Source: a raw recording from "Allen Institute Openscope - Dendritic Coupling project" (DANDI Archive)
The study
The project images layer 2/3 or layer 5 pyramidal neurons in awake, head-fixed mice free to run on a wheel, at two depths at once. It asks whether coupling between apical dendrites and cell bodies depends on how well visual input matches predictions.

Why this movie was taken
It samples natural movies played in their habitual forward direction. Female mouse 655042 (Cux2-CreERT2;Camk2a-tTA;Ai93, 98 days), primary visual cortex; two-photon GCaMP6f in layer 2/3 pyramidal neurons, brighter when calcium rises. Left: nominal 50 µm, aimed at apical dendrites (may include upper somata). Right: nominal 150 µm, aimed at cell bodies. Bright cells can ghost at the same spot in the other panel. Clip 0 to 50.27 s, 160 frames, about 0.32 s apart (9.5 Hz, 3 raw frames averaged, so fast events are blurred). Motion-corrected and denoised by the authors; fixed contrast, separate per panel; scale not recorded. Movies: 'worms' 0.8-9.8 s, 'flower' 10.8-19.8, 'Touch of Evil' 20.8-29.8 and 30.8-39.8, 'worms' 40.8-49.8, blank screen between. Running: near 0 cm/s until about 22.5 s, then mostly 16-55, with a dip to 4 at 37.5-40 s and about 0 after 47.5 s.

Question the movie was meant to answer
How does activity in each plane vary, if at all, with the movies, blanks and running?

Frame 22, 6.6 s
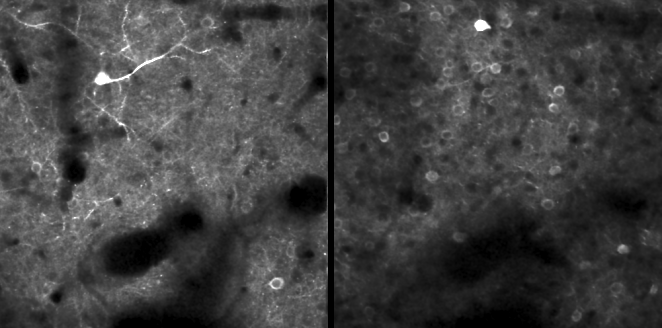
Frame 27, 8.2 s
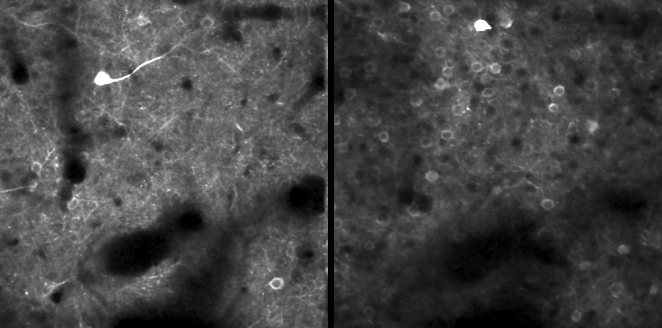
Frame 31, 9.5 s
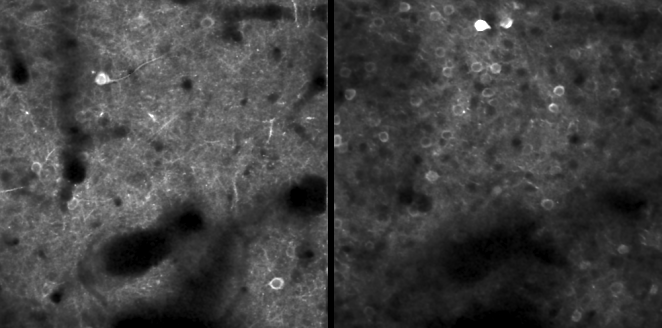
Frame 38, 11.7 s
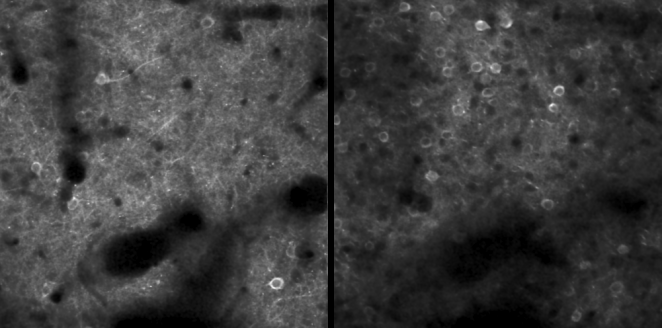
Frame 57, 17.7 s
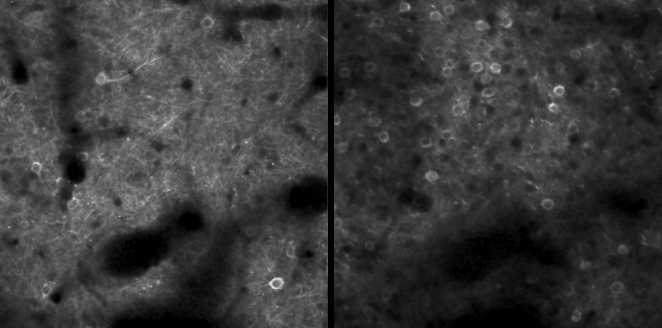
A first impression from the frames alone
Shallow activity recurs about 5.6-6.9 s after onset in all five presentations, whichever movie is playing. Seen: the upper neuron bursts or peaks at 6.6 s ('worms', about 5.8 s in), 16.4 s ('flower', 5.6 s in), 26.9 s and 37.0 s (both 'Touch of Evil', 6.1-6.2 s in). In the repeated 'worms' it stays quiet, but a dendritic chain lights at 46.8 s (6.0 s in). The fork peaks 6.4-6.9 s in on four of five presentations (7.3, 27.2, 37.3, 47.7 s) and misses 'flower'. The notes treat the matching delay across different movies only as evidence against scene coding. Inference: the shared factor may be elapsed time within a fixed 10 s trial, such as learned timing in a habituated mouse, or an infraslow cycle of roughly 10 s in arousal or vascular tone that happens to match the trial length. Chance is a serious rival: there are five trials, the delay was chosen after looking, the neuron bursts often, and the contributing cells differ.

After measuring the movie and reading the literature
Six-second echo across movies is probably coincidence
In one mouse, some upper visual-cortex cell or dendrite lit up about six seconds into each of five film clips, but no single one did so in all five, and 17 showings in four other recordings (three mice) had no excess of activity at that time.

The claim is that shallow layer 2/3 activity recurs about 6 s after onset in all five presentations, whichever movie plays.

The events are real calcium transients that outline neurites, with shifts within 0.14 px. The neuron peaks 5.6-6.5 s into four of five presentations, the fork 6.4-6.9 s into four of five, and a dendritic chain about 6 s into the last. Five of five holds only for the union. The largest peak of shallow area lies in the window in two of five: in 'flower' the neuron's bigger burst is near 3 s, and in the first 'worms' the fork's bigger peak is at 7.7 s.

Shifting each trial independently and allowing any delay gives p 0.025 for shallow area, 0.045-0.080 with other scorings, and 0.18 for events in the union. The deep plane shows nothing. None of these corrects for choosing the pattern after looking.

The independent test came out against the claim. Across 17 forward presentations in four other recordings (three mice), 5.6-6.9 s holds no excess (z 0.05, p 0.39). That test would usually catch six of 17 aligned trials but only half the time four. Four of 17 have their largest peak there, all the same movie in one mouse.

Some results go the other way. In the main clip the best pattern match is between different movies (r 0.51), and most of the different-movie similarity comes from around 6 s, though it is not significant (p 0.127). In the other recordings 18 different-movie pairs share a weak shallow time pattern (r 0.063, p 0.002), concentrated at onset or at other times, not at 6 s. So I do not claim that elapsed time leaves no trace, only that this 6 s delay is not supported. Movie-locked activity is much stronger where it occurs: r 0.51 for three 'flower' pairs in mouse 690226.

A free 10 s rhythm has no autocorrelation peak. Running changes near 27, 37.5 and 47.5 s may explain three events; 2.5 s bins cannot order them.

Processing: averaging three frames blurs timing by about 0.3 s and the authors' denoising may smooth it, but neither should create alignment over 10 s. Excerpting could: five trials from a long session, inspected for patterns, readily yield one.

Seen: the transients and their delays. Inferred: chance, with scene and state contributing. Untested: arousal, learning, scene frames, the session's other trials.

No paper for this dandiset was found. Nearest opened is PMC8397750, sparse movie-timed episodes; a delay common to different movies would be new, but is not established here.

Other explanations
1. Locomotion or arousal transitions (14%). For: running falls to 4 cm/s in the 37.5-40 s bin and to about 0 after 47.5 s, next to events at 37.3 and 47.7 s; it rises around 25-27.5 s, next to the 27 s burst (3 of 5). Against: the mouse is still at 7 and 16.4 s (2 of 5). Not testable: 2.5 s bins, no pupil.
2. Scene content that happens to sit near 6 s in each movie (8%). For: same-movie shallow patterns match in this clip (2 pairs, mean r 0.18, p 0.040); clear in mouse 690226. Against: 'Touch of Evil' pair alone r 0.11 (p 0.25) shallow and -0.29 deep. Stimulus frames unavailable.
3. Elapsed-time or learned trial timing (4%). For: p 0.025 in this clip; weak cross-movie time pattern elsewhere. Against: no 6 s excess in 17 other presentations; deep plane negative; no structure in all five. Learning untestable here.
4. Free-running ~10 s arousal or vascular cycle (2%). Against: shallow autocorrelation -0.21 to -0.08 at 9.5-10.4 s; 0.18 at 10.4 s in the blank/Gabor clip, with no fold. Median-background folds do peak at 6.2 s here and in 656228, and 5.6 s in 690226, but were not tested for significance and include neurite light.
5. Motion or splicing (<1%); events trace neurites.

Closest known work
Nearest opened: PMC8397750 (passages): L2/3 V1 neurons in awake mice fire sparse episodes at fixed times in a repeated natural movie, with variable gain. Same: sparse bursts, varying gain. Differs: one movie, so timing belongs to the movie. Left as new: a delay common to different movies, which is not established here.
PMC13496207 (opened in passages): elapsed-time information in L2/3 of medial visual cortex and PPC in passive mice, also naive, from stimulus-evoked kinetics. Differs: 0.5-2.5 s intervals after 0.2 s audiovisual stimuli.
PMC7973048 (opened in passages): V1 persistent activity, including delayed peaks, after cues; neutral pairing does not create interval timing.
PMC11023696 (not opened; abstract): visually entrained vasomotion at 0.25 Hz.
PMC6974354 (not opened; abstract): widespread layer 5 tuft transients coupled to soma.

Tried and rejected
Median-background and dark-pixel traces as vascular or light-leak signals: contaminated by neurites and crosstalk, not significance-tested. Autocorrelation for a 10 s cycle: none. Blank/Gabor clip: field registers (r 0.72) and the neuron bursts once at 15.8 s, so it cannot test movie timing. rec_15984736 as same-cell replicate: fields did not match (r 0.13, 0.22). 656228 'flower' peaks as independent support: fixed window p 0.015 shallow and 0.037 deep go against my reading, but any-delay p is 0.16 and 0.43, four of five trials are one movie, cells differ, and 'flower' is the weakest trial here (z 0.1). Earlier per-pair counts of pairs beating every shift were replaced by a joint per-trial shuffle, because overlapping pairs and correlated shifts inflate them.

